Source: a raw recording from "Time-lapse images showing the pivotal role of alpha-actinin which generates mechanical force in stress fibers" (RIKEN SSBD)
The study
The authors use mouse C2C12 myoblasts expressing either an shRNA against all four isoforms of the actin crosslinker alpha-actinin (a knockdown) or a non-targeting shRNA. They record stress fibers by confocal time-lapse, GFP-actin turnover by FRAP, and migration of sparse cells by phase contrast.

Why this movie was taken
It is one of several control recordings, collected for comparison with similar recordings of knockdown cells. A live cell expressing the non-targeting shRNA is on a fibronectin-coated dish, 3-8 h after seeding, at 37 C and 5% CO2. Green is myosin IIA-GFP; magenta is LifeAct-mCherry (filamentous actin, including stress fibers); overlap looks white. There is one panel, a single laser-scanning confocal plane, so anything above or below it is not seen. 21 frames, 30 s apart, cover 0 to 10 min; 0.122 µm per pixel, field 117 µm wide. No stimulus or drug is recorded. Each channel has its own fixed contrast, so colour balance does not give relative protein amounts. Drift and bleaching are not corrected; gradual overall dimming or a colour shift is probably photobleaching (inferred). The recording was not chosen for what it shows and may be uneventful.

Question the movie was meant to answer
How, if at all, do myosin IIA and actin in the stress fibers of a control cell change in arrangement or position over 10 min?

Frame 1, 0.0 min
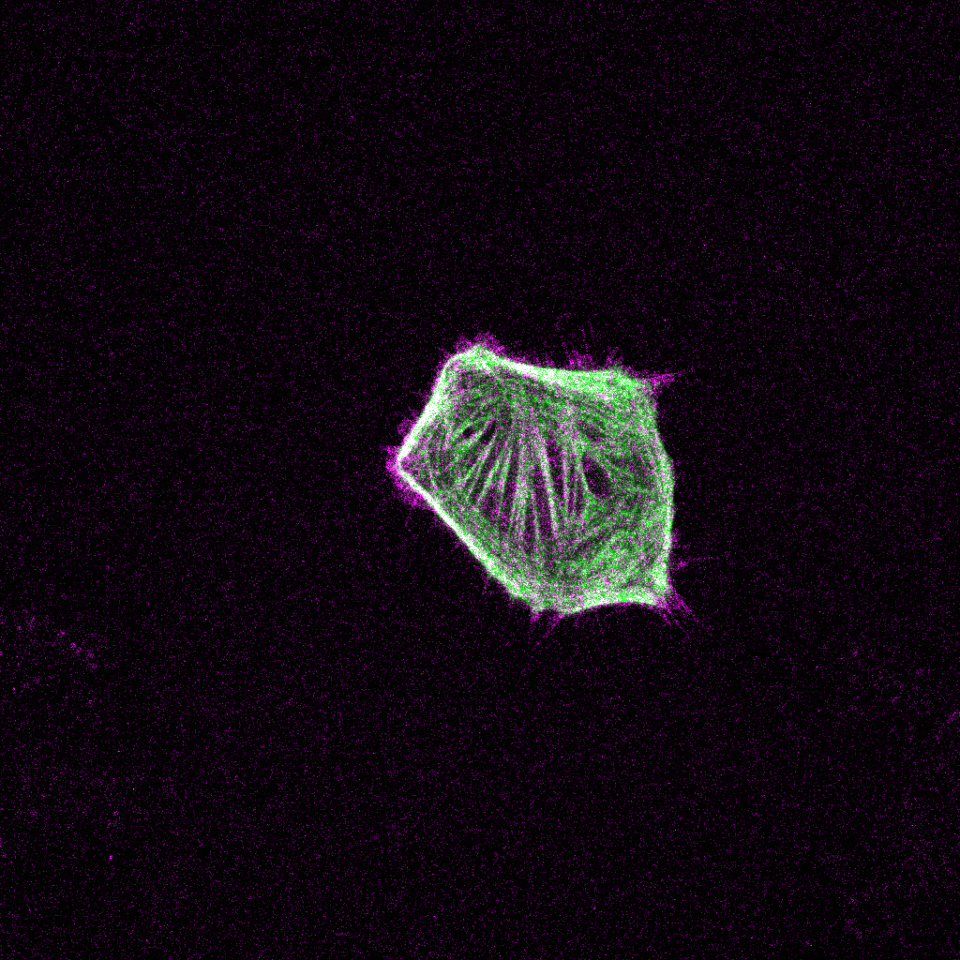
This C2C12 myoblast is holding itself under tension on fibronectin. Its stress fibers are bundles of actin filaments, crosslinked partly by alpha-actinin, in which bipolar myosin IIA filaments slide actin and generate contractile force. In adherent cells generally, integrin adhesions anchor many such bundles and pass that force to the substrate; adhesions are not labelled here. The non-targeting shRNA should leave alpha-actinin in place, so the movie asks how far normally crosslinked bundles shift, merge or hold position over 10 min, as a baseline for the knockdown.

The cell, about 35 µm across, is polygonal. Myosin IIA and LifeAct overlap strongly in thick cables along its edges. Most of these run straight or bow slightly inward between corners, as expected of contractile bundles pulling between anchored points; the side opposite the pointed corner instead bulges outward by about 2 µm, so it is probably held at points along its length too. Inside, thinner, roughly parallel fibers carrying both markers fan across the central cell, surrounded by a denser myosin-rich meshwork. A few dark gaps interrupt this network; they could be openings between bundles or vacuoles excluding the cytoskeleton. Beyond the cables, especially at corners, short fringes and spikes show LifeAct with little myosin, probably small ruffles, filopodia or retraction fibers. One frame cannot say whether the cell is spreading, retracting or at steady state.

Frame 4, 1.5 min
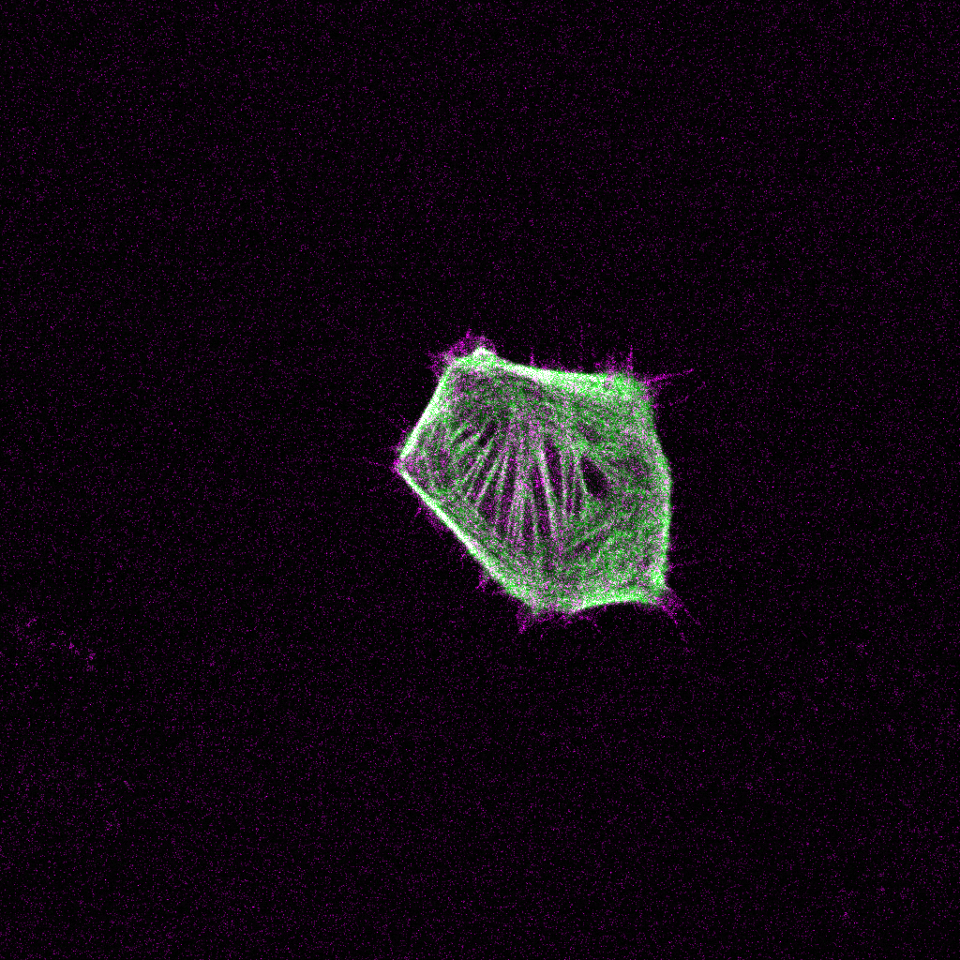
The myoblast keeps its contractile framework nearly fixed while actin at its margin remodels within tens of seconds. The edge cables still run between the same corners, shifting by no more than about half a micrometre, and the central fibers keep their spacing and fan-shaped order, with no clear merging, breakage or sliding. Tension and anchorage are therefore probably close to balanced, though a steady position does not mean static molecules: actin and myosin can exchange within a bundle without moving it.

Outside the cables, the LifeAct-rich, myosin-poor fringe at the pointed side corner shrinks stepwise to a few thin spikes. At the neighbouring upper corner the fringe first shrinks too, then regrows between 1.0 and 1.5 min, while the lower corner keeps a changing set of short protrusions. Such unlike timing at neighbouring corners suggests local actin assembly and withdrawal, probably ruffles and filopodia, rather than whole-cell spreading or retraction. This makes purely passive retraction fibers a less likely explanation for all the fringes. The dark gaps persist among the fibers, but their nature remains unresolved.

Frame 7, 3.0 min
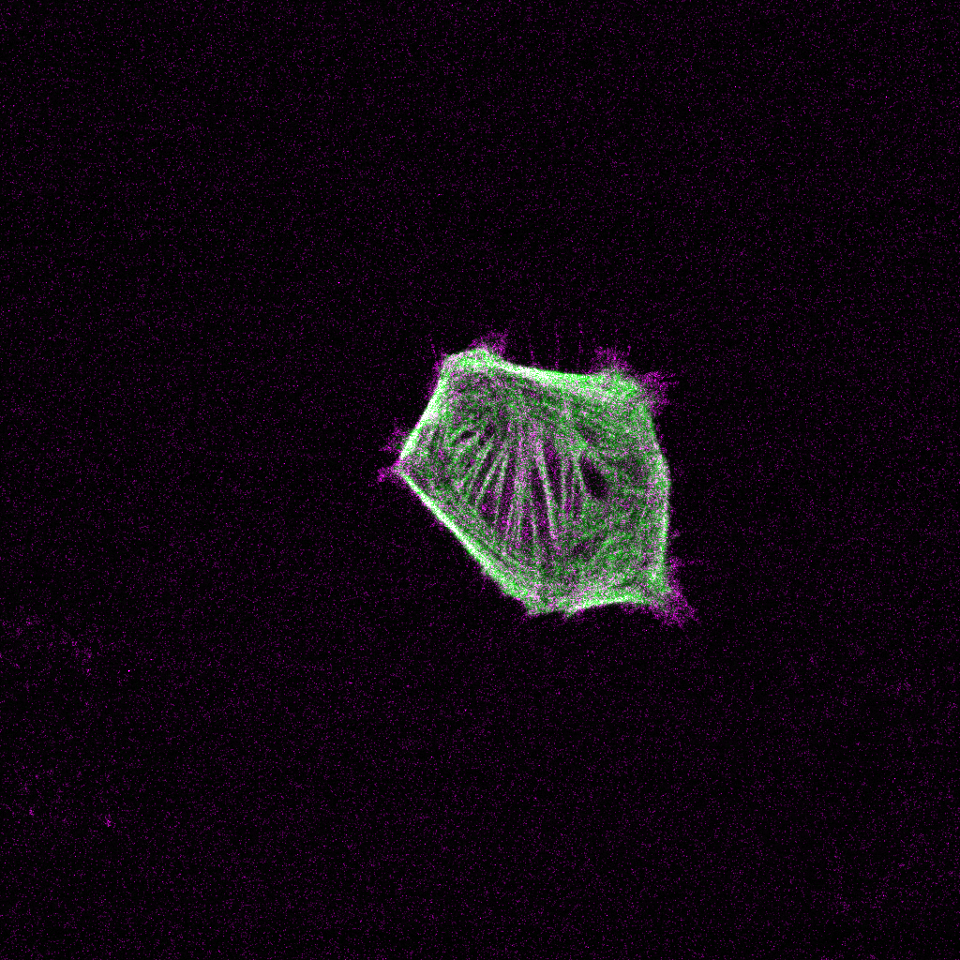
The myoblast keeps probing its surroundings from its corners while its contractile frame holds nearly still. At the two corners on the side away from the pointed one, long LifeAct spikes give way over about a minute to shorter, broader fringes, probably as branched actin networks fill in between or replace filopodia. The pointed corner, which had lost much of its fringe earlier, regrows small protrusions on the flank facing the upper corner and then at its tip, so withdrawal there was reversible. The upper corner moves its fringe from one flank to the other. Meanwhile the lower corner and the adjoining long straight edge lose most of their spikes.

These new fringes contain little myosin IIA, as expected for young protrusions that assemble actin faster than myosin filaments build up. Fibroblasts confined to square adhesive islands and stimulated with PDGF also extend lamellipodia mainly from corners, where adhesions concentrate [PMC3237434]; here, taut cables may likewise restrain the edges between them. None of these protrusions yet carries a cable outward: the edge cables shift by only about 0.2-0.3 µm and the central fan keeps its order, with no clear fusion or breakage. Edge actin remodeling and bundle position therefore remain largely uncoupled on this timescale.

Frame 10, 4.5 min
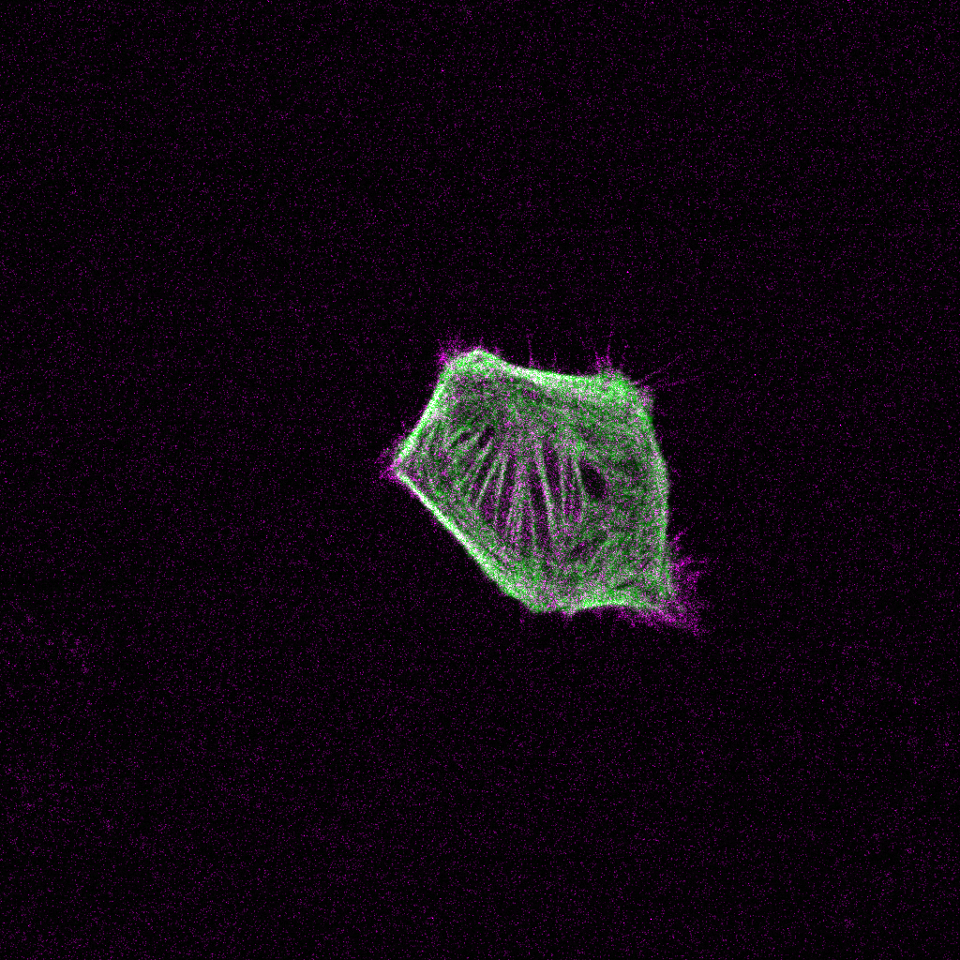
The myoblast is shifting its protrusive effort between corners, and for the first time a contractile cable follows. At the far corner nearest the lower corner, the LifeAct-rich fringe roughly doubles its area by 4.0 min, reaching about 5 µm out, then frays into spikes and spreads along both adjoining edges. The other far corner does the reverse: its broad fringe thins to a few long, fine spikes. This weakens the earlier idea of one-way filling-in, because sheets and spikes now appear to interconvert. Probably the branched network is disassembled or pulled back while bundled, filopodium-like actin persists, although sheets lifting out of the confocal plane would look similar.

At the upper corner, the protrusion fades on one flank and appears on the other, so local assembly probably relocates.

The large sheet stays poor in myosin IIA over most of its width, but myosin fills in at its base. The inward-bowed cable between this corner and the lower corner moves outward beside it by about 0.7 µm, so its curve flattens. New adhesions under the sheet may give the cable a more distant anchor. The central fibers and dark gaps keep their order.

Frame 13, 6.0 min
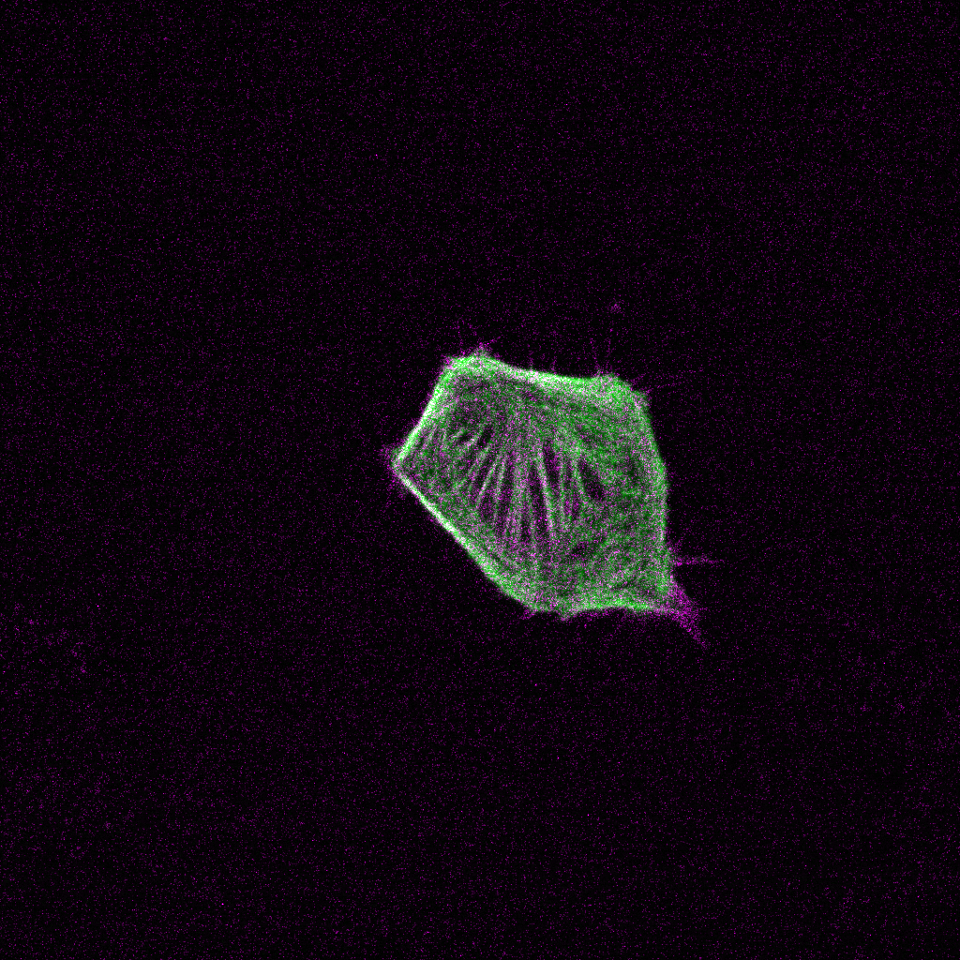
The myoblast now withdraws most of its actin sheets at several corners together, so protrusion is no longer simply traded from one corner to another. At the far corner nearest the lower corner, the LifeAct fringe stays broad at first. Within about a minute its flanks then clear, leaving a tapered tail about 6 µm long. The upper corner's broad fringe shrinks to a small tuft and fine spikes, and the pointed corner keeps only a thinner rim.

Branched actin is probably disassembling or being pulled back faster than new actin is added, while bundled actin lasts longer. The straight spike beside the tail is not simply a remnant of this sheet: a spike appeared on the same line at the start and intermittently since, and the sheet advanced past its base before clearing. A substrate-attached filopodium or retraction fiber fits that fixed path; in spreading fibroblasts, lamellipodia can overrun filopodial shaft adhesions in this way [PMC4167701].

The cable beside the withdrawing sheet keeps the outward position it has just gained, so the frame does not spring back as the sheet goes. The other far corner does the opposite: its myosin-rich margin retreats by almost 1 µm as its sheet disappears. The central fan keeps its order, while the largest dark gap begins to narrow.

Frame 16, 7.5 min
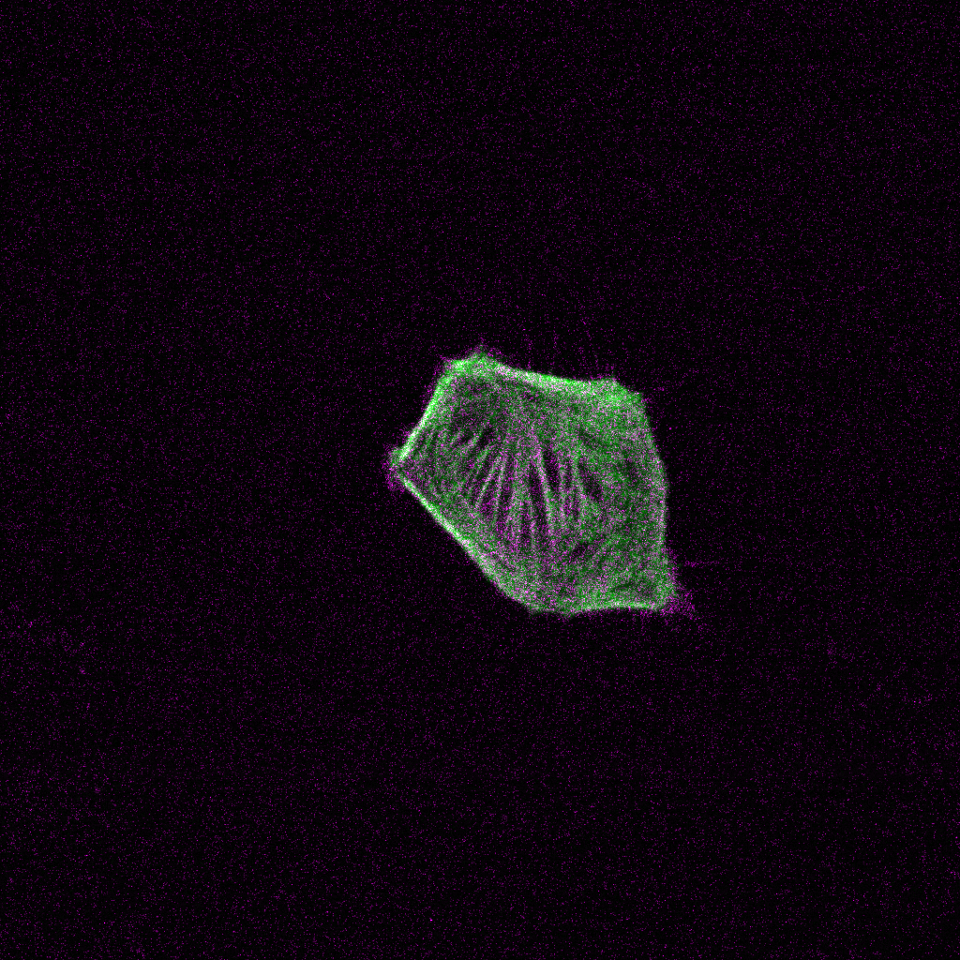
The myoblast goes on dismantling the tail at the far corner nearest the lower corner, while its contractile frame slowly contracts on the opposite flank. Over 90 s the brighter part of the LifeAct tail recedes by about 3 µm and its outer part dims to a faint tuft, although the faint tip still reaches nearly as far. This loss exceeds the dimming of the cell interior, so bleaching alone does not explain it. At the pointed corner the fringe persists and rearranges around the tip without clear net gain, so withdrawal at one corner is not a cell-wide shutdown.

The straight spike beside the tail fades but keeps nearly the same length and direction. It may be a filopodium or retraction fiber attached to the substrate, although actin loss, bleaching and a focus change cannot be separated here.

The shrinking tail leaves its corner in place. At the other far corner, the myosin-rich tip is blunted by up to 2 µm and the adjoining upper edge creeps inward, probably as an anchor yields to cable tension. In the central fan, fibers keep their order, but the largest dark gap narrows by about a third as myosin and LifeAct appear within it. Cortical meshwork may be filling it, or a vacuole may be shrinking or leaving the plane.

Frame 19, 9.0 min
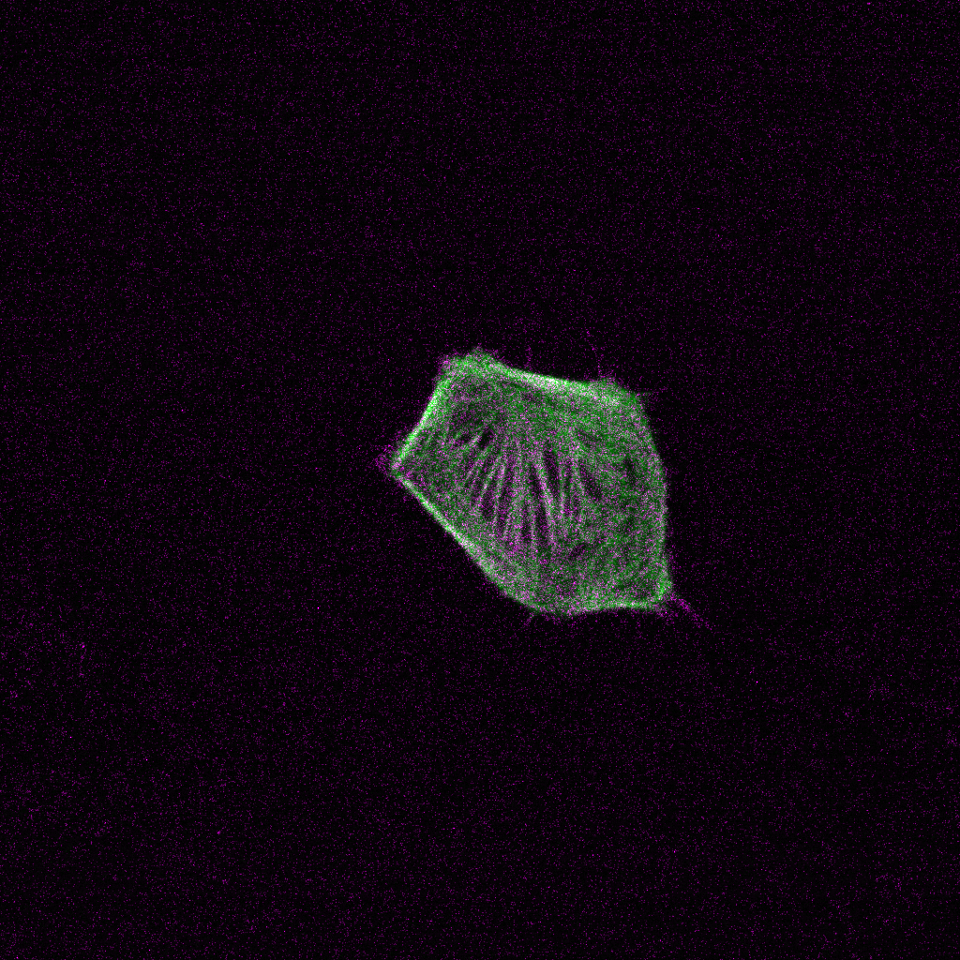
The myoblast is condensing the last of the tail at the far corner nearest the lower corner into narrow actin bundles. The diffuse LifeAct tuft clears from its flanks over about a minute, leaving one or two sharp spikes reaching roughly 5 µm, about as far as the faint tuft did. Branched actin probably disassembles while bundled filaments persist or coalesce; retraction fibers remain possible. The straight spike beside them fades almost from view.

The pointed corner moves its fringe from around the tip toward the flank facing the upper corner, and a few short spikes appear near the lower corner, so local protrusion continues.

The central fibers keep their order, and the upper edge creeps inward only slightly more, so the faster blunting of its far corner is slowing. The largest dark gap keeps narrowing while a smaller one sharpens in the meshwork toward the bulging side, so the network between bundles is being rearranged rather than uniformly filled. Persistence of the fan suggests stable crosslinking and anchorage, but this control alone cannot show how much depends on alpha-actinin.

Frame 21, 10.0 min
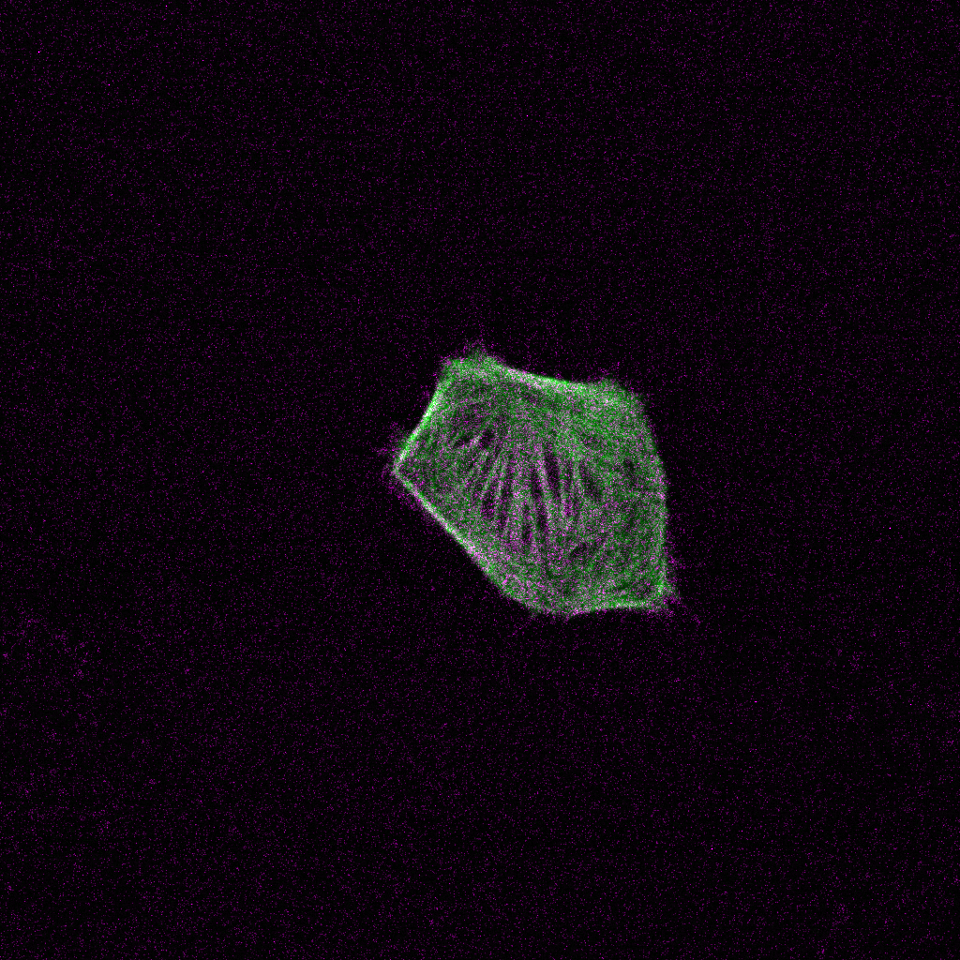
The myoblast ends the recording still exchanging protrusions around a contractile frame that keeps its plan but has slowly drawn in on one flank. At the far corner nearest the lower corner, the sharp LifeAct spike persists for the first half-minute, then fades, leaving a dim spot on its former line, so the bundled actin that outlasted the sheet is also temporary. It is probably disassembling or being pulled in, although bleaching or a focus change could exaggerate the loss. The other far corner loses its long fine spikes within 30 s and keeps only a short fringe. Meanwhile the upper corner builds a small tuft, actin spreads along the pointed corner's flank on the long edge, and a faint spike extends near the lower corner.

Over these 10 min, most sheets come and go within a minute or two, while the central fan keeps its fibers and spacing without clear merging or breakage, probably through crosslinking and anchorage. The upper edge has moved inward by about 1 µm and its far corner by about 2 µm, whereas the cable between the lower corners has settled about half a micrometre outward. Several edge bands have also lost more myosin and LifeAct than the interior, so they may be thinning, although a slight focus change could contribute. Molecular exchange within bundles remains invisible here.

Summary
This control myoblast pulls against its anchored corners with bundles of actin and myosin IIA, while LifeAct-rich, myosin-poor protrusions come and go outside. Alpha-actinin probably helps hold the bundles together, though neither it nor adhesions are labelled.

By 3 min the two far corners replace long spikes with broader fringes, while the pointed corner loses and partly regrows its own. At 3-4 min the far corner nearest the lower corner doubles its fringe area, then narrows it into a tail by 6 min as the other corners reduce theirs. The tail dims by 7.5 min, condenses to spikes by 9 min, and leaves little by 10 min. Branched actin is probably disassembling while filopodia or retraction fibers last longer; one straight spike is seen on and off along the same line for about 9 min.

The central fan keeps its layout, but the frame remodels slowly around it. The upper edge moves inward by about 1 µm, the far corner it joins by about 2 µm, and the bulging far side by about 1 µm. The cable beside the largest sheet instead moves outward. The largest internal gap keeps its size for about 4.5 min, then shrinks to roughly a third.

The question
Myosin IIA and actin stay together in the same main bundles for 10 min, with no clear fusion, breakage or large-scale sliding in the central fan. Positions change locally: one flank draws in, while the inward-bowed cable between the lower corners flattens by 0.5-1 µm from 3.5 to 6 min and mostly stays there. Faint spots elsewhere in the field shift by only about 0.2 µm, so drift does not explain this. Several edge bands lose more myosin and LifeAct than the interior does, most clearly after 6 min; they may be thinning, though focus could contribute.

The movie answers partly. Overall arrangement is clear, but dimming and noise hide fine fibers late, one plane misses height changes, and molecular exchange and alpha-actinin's contribution cannot be judged from one control cell.

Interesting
1. The largest dark gap narrows from about 2.3 to 1.2 µm wide between 4.5 and 10 min but remains as a slit, while a smaller gap sharpens toward the far side. Cortical meshwork could be filling it, or a vacuole could be shrinking or leaving the plane. Confidence is high that it shrinks in this plane, low on the cause. Z-stacks with membrane and fluid-phase dyes would distinguish these.

2. The two far corners behave oppositely. The upper one loses its sheet and is blunted, mostly between 4.5 and 8 min; at the lower one the neighbouring cable advances while its sheet is out. Adhesions may yield to cable tension at one and mature under the sheet at the other. Confidence is high in the movements, low in the mechanism. Paxillin imaging with traction microscopy, then laser cutting of the cable, would test it.

3. Sheets at corners give way to spikes, most clearly at 3-4.5 min at the upper far corner and 7.5-9 min at the lower one, but the straight spike predates the sheet beside it. Branched and bundled actin may have different lifetimes. Confidence is moderate in the sequence, low in filament identity. Imaging Arp2/3, fascin and membrane, with acute Arp2/3 inhibition, would separate filopodia from retraction fibers.

